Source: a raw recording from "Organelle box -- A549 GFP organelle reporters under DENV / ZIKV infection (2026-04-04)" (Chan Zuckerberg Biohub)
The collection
Live A549 human lung adenocarcinoma cells, each well carrying one GFP-tagged organelle marker, were imaged in 3D every 6 h on a spinning-disk confocal, either uninfected or infected with Dengue or Zika virus, so that organelles can be compared between conditions over time. The GOLGA2 line has two wells per condition, 18 fields per condition.

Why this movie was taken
It is one field of an uninfected control well (B1), a reference for the infected wells. It was not chosen for what it shows and may be uneventful. Left panel: GFP-tagged GOLGA2, a Golgi marker, in grey (maximum projection that may not span the full cell depth; gamma 0.7; fixed contrast; brightest parts can saturate). Right panel: label-free phase of the same field, one plane. 0.352 µm per pixel. Only 5 frames, at 0, 6, 12, 18 and 24 h after the first; in the infected wells, filming began a few hours after virus addition. Cells can move, divide or detach unseen between frames. There is no correction for bleaching, drift or focus, and the predicted nucleus and membrane channels are not shown.

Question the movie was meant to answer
In uninfected cells, what do the GOLGA2 signal and the cells in phase look like over 24 h, and does either change?

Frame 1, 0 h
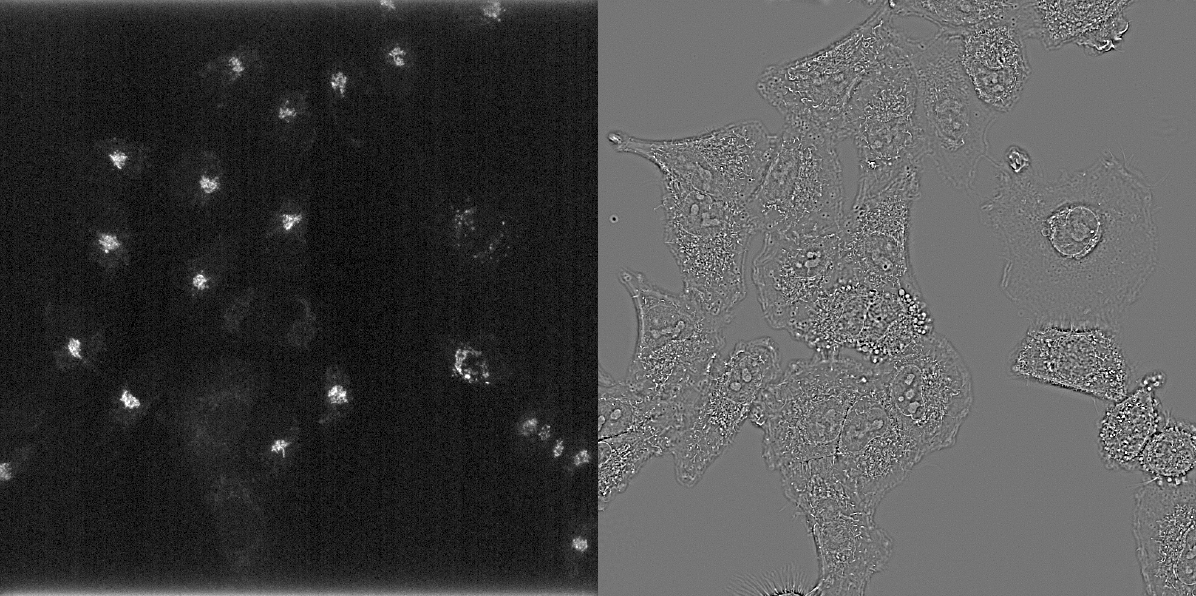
These A549 lung epithelial cells carry GFP on GOLGA2 (GM130), a cis-Golgi matrix protein that, from other work, helps tether incoming vesicles and link stacks into a ribbon. Dynein normally gathers that ribbon along microtubules beside the centrosome; it disperses in mitosis, when microtubules are lost, or under some stresses. Dengue and Zika viruses assemble at the ER and mature through the Golgi, so this uninfected well shows how much Golgi shape and cell health vary without virus.

At the start, most labelled cells hold one compact, juxtanuclear Golgi of tightly packed, knotted elements, as expected of interphase cells with an intact ribbon. In phase they form a loose, spread island with clear nuclei and nucleoli and open space to grow into. The Golgi is already not uniform: the very flat, isolated cell has scattered puncta around its round nucleus, and the dense cell beside it has a looser, partly ring-like Golgi. The rounded pair nearby carries four clusters in a row, two in each cell. That fits a recent division: as mitosis ends, each daughter rebuilds two separate ribbons, one near the centrosome and a smaller one near the midbody, before they fuse [PMC4679863]. Several other cells in the island show only faint haze, probably from low expression or a Golgi outside the projected depth. One central, GOLGA2-poor region is crowded with vesicle-like granules.

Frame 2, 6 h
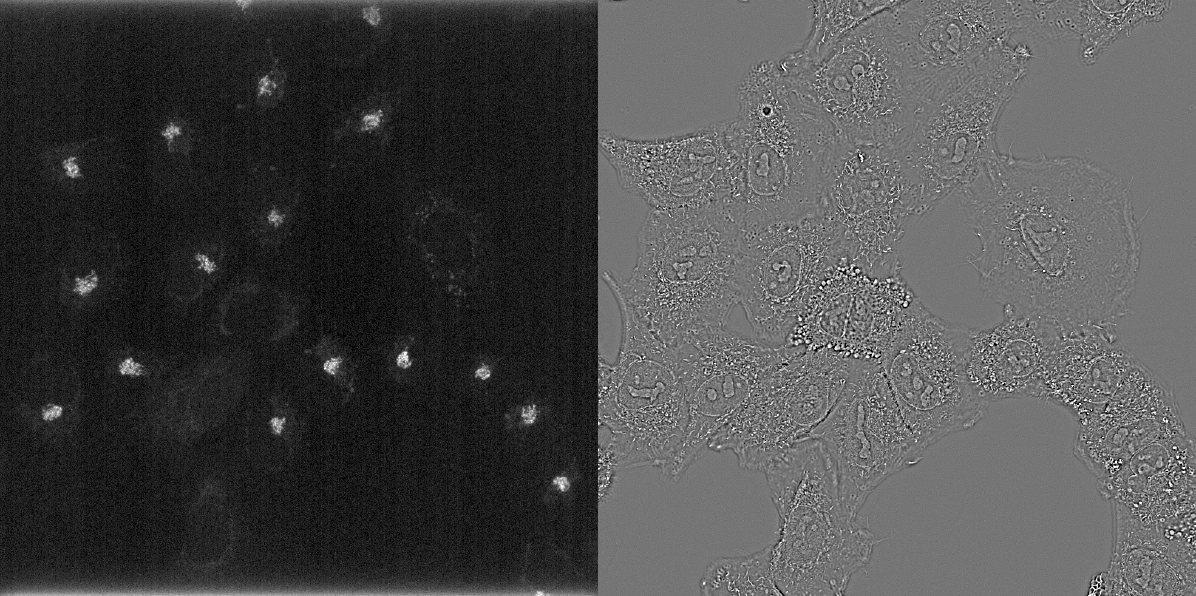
Most cells keep a single compact juxtanuclear Golgi while they migrate and spread. The knotted GOLGA2 clusters have shifted along with their cells but remain tightly packed, so the dynein-driven gathering of the ribbon probably keeps pace with movement. The island has closed gaps and is now joined by a continuous bridge to the formerly separate dense cells.

The clearest reorganisation is in that bridge. The rounded pair has flattened, and its four GOLGA2 clusters have become two compact Golgi, one per cell, with about the same total signal. This is what fusion of each daughter's two early ribbons would give, and it favours a completed division over lasting stress. The dense cell with the ring-like Golgi is no longer recognisable; in its place lie two smaller, flatter cells, each with one small compact Golgi, together carrying roughly the GOLGA2 signal of the ring. It probably divided unseen, its looser Golgi perhaps reflecting the ribbon unlinking of G2.

The large flat cell still has only scattered perinuclear puncta, now fainter and in a wider ring as its nucleus flattens, so its dispersal has lasted or recurred. The granule-packed central region also persists. Two nuclei pressed together can be made out under the granules, inside one ring of faint GOLGA2 haze, so it is a binucleate cell or a tight pair of daughters.

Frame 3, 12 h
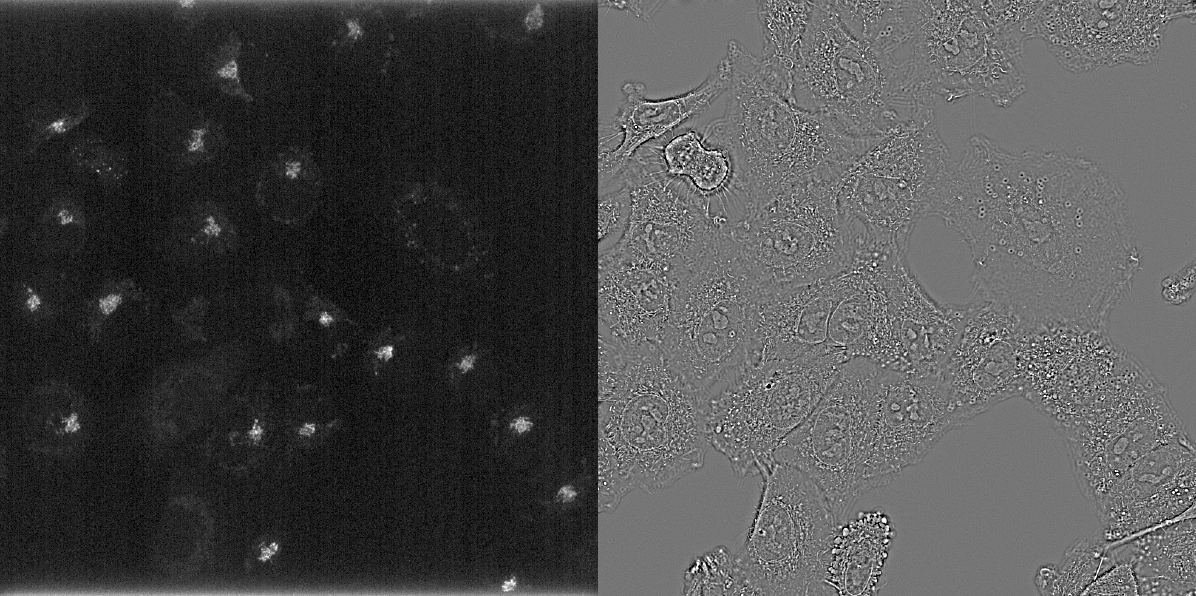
One cell is now dividing, and its Golgi is dispersed. At the island's free margin it has rounded into a dumbbell held by retraction fibres, consistent with cytokinesis, and its GOLGA2 is reduced to fine puncta and haze. In other cells, mitotic phosphorylation of GM130 helps break up the ribbon, which rebuilds in each daughter as mitosis ends; this cell has probably not yet rebuilt it. That makes unseen division a more plausible source of the earlier loose Golgi.

Interphase cells keep compact juxtanuclear Golgi as the island spreads and closes gaps. A typical Golgi is about a sixth dimmer than six hours before without breaking up. Bleaching, focus or reporter shared out by division could each contribute.

The large flat cell keeps scattered perinuclear puncta and now shows many small, round, vacuole-like bodies, so its dispersal looks persistent rather than mitotic. The central granule-packed cell, or pair, has flattened and its dense granules are no longer heaped up. The same two nuclei still lie pressed together, flanked by faint GOLGA2 haze, so it has most likely spread in place rather than divided in this interval or left.

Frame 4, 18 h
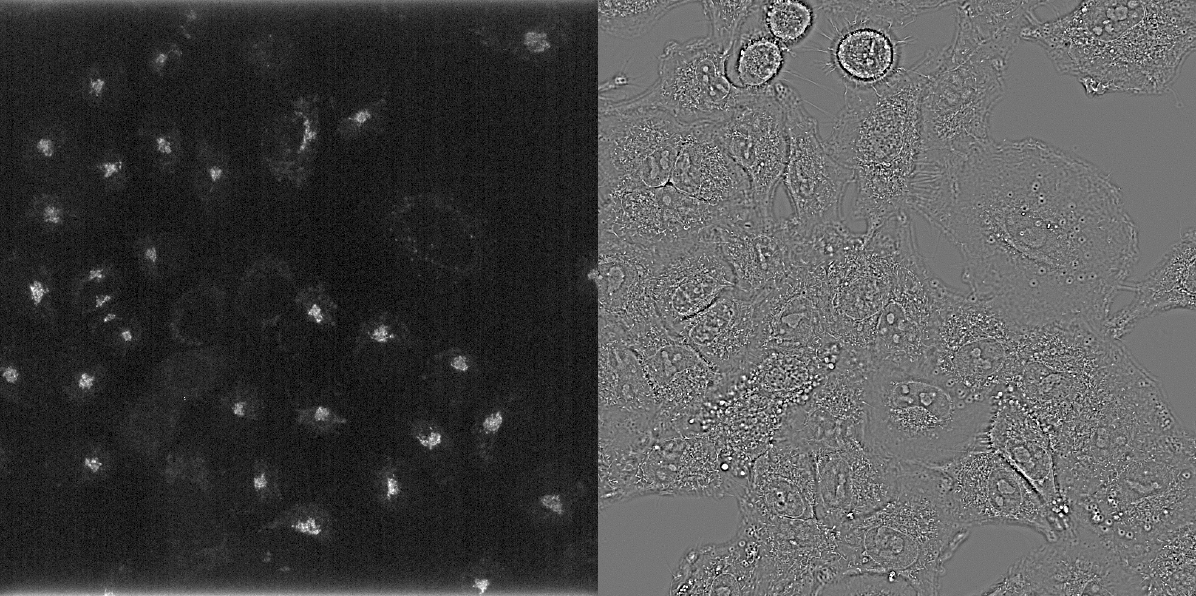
The population is still growing, and its Golgi now appear at several stages of the division cycle. At the edge of a remaining gap, a round cell anchored by retraction fibres has only diffuse GOLGA2 haze, consistent with mitosis and a dismantled ribbon. Near it, two touching round cells, probably new daughters, carry small separate clusters, suggesting reassembly. Deeper in the sheet, where one cell with a single large Golgi lay before, two flattened neighbours with a sharp shared border have four clusters in a row, two on each side. This is the twin-ribbon stage again, as in the pair seen at the start. The cell seen in cytokinesis is gone; flat cells with compact Golgi now occupy that area, so its daughters probably recovered.

More compact Golgi are visible as the sheet fills in, so there is no general dispersal or loss of signal. One upper cell has a stretched ribbon along its nucleus, cause unclear. The large flat cell keeps its puncta and vacuole-like bodies.

Dense granules now crowd a different GOLGA2-poor cell. The earlier granular pair stays flat, its two nuclei now apart and each ringed by haze. The neighbour beside it, which had one nucleus and one broad haze, now shows two hazy bodies packed around with granules. It has probably divided, and the granules may be ordinary vesicles heaped up while daughters are still thick.

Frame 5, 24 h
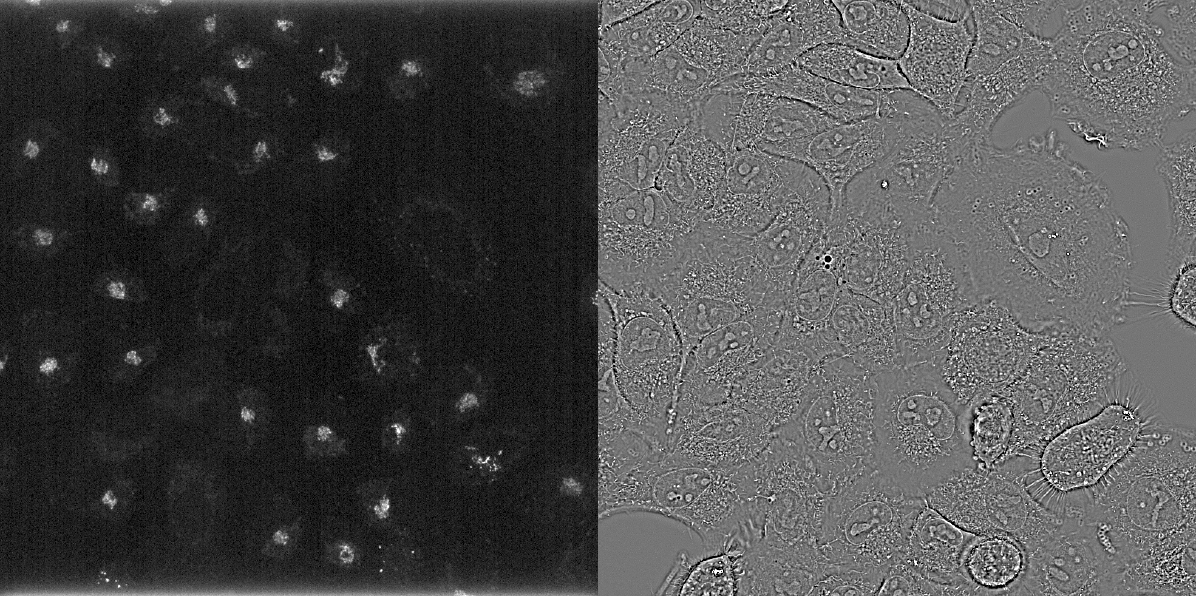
The sheet keeps dividing and filling in, and its Golgi keep cycling between dispersed and compact. The rounded cells around the upper gap have given way to flat neighbours with tight shared borders and mostly single juxtanuclear GOLGA2 clusters, so they probably finished mitosis and rebuilt their ribbons unseen. The row of four clusters is gone; two compact Golgi, one on each side of the same kind of shared border, carry about the same total signal, fitting fusion of each daughter's twins.

New rounding cells appear elsewhere in the sheet. An elongated one with retraction fibres holds scattered bright fragments, a round one only small puncta, and a contracted one at the lower margin a few bright dots, consistent with Golgi breaking up or reassembling around mitosis. Another contracted, thick cell still holds one compact Golgi, so a change of cell shape alone need not scatter the ribbon. A flat, granular cell nearby has a loose Golgi, cause unclear.

The large flat cell keeps faint perinuclear puncta, and its vacuole-like bodies are still there. The granule-crowded daughters have in turn flattened into two GOLGA2-poor cells, as the first granular pair did before. Across 24 h, most interphase Golgi stay compact, with no general dispersal.

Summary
In interphase A549 cells, GOLGA2 (GM130) marks a cis-Golgi ribbon that, from other work, dynein gathers near the centrosome; cells disperse it to divide and then rebuild it. At 0 h, most labelled cells in a loose island hold one compact juxtanuclear Golgi, while a rounded pair, probably new daughters, has two clusters per cell. By 6 h that pair has one Golgi each, and a cell with a loose, ring-like Golgi has probably divided unseen. At 12 h a dumbbell-shaped cell, consistent with cytokinesis, has only puncta and haze. At 18 h a round cell shows haze alone, two round neighbours hold small clusters, and a flattened pair again has four clusters in a row. By 24 h those areas contain flat cells with mostly compact Golgi, while new rounded cells elsewhere carry fragments. Total signal is roughly kept when four clusters become two, as fusion of each daughter's twin ribbons predicts [PMC4679863]. The sheet thus grows, probably by division plus some migration, while its Golgi cycle between states. One large flat cell keeps scattered puncta throughout.

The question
The movie answers this partly. In all five frames, most labelled interphase cells keep one compact juxtanuclear Golgi, with no general dispersal. Compact Golgi rise from under 20 at 0 h to about 30 at 24 h, and cell-free area falls from about 38% to 4%, without widespread cell loss. Signs of division, from twin clusters at 0 h to rounded cells with dispersed GOLGA2 at 12, 18 and 24 h, suggest mitosis as the main source of change. A typical Golgi ends about a sixth dimmer. The other three uninfected fields examined, from both control wells, dim by about 10 to 25%, so this is a property of the assay or of growing cultures; bleaching, focus and dilution by division are not separated. In one Zika-exposed field the same measure falls by about half, and many Golgi look loose at 24 h, but a single field proves no effect. Six-hour gaps hide the transitions, and a few fields cannot set the normal range.

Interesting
1. The large flat cell keeps scattered GOLGA2 around its nucleus from 0 to 24 h, while the puncta dim and spread into a wider ring and vacuole-like bodies become prominent from 12 h on. Persistence is clear; senescence, polyploidy or stress are guesses, though GM130 does disperse in senescent fibroblasts [PMC4661525]. Staining for DNA content, senescence-associated β-galactosidase, microtubules and a second Golgi protein would separate them.

2. Several central cells show only perinuclear GOLGA2 haze in every frame, and similar cells occur in fields of the other control well. Mosaic or silenced reporter expression seems likeliest, with an out-of-range or truly dispersed Golgi possible. GM130 antibody staining through full-depth stacks would decide, and matters because such cells could be miscounted as virus-altered.

3. Dense granules crowd two different GOLGA2-poor places in turn: a cell with two nuclei at 0 and 6 h, flat by 12 h, then its neighbour at 18 h, flat by 24 h. The neighbour had one nucleus before and two hazy bodies when granular, so crowding may mark daughters still spreading after division. Lipid droplets or lysosomes are possible; lamellar bodies are less likely, since in one study A549 cells still had plain lipid droplets at 11 days and lamellar bodies only by 21 [PMC5085087]. Lipid dye, LAMP1 labelling and frames every few minutes would test this.

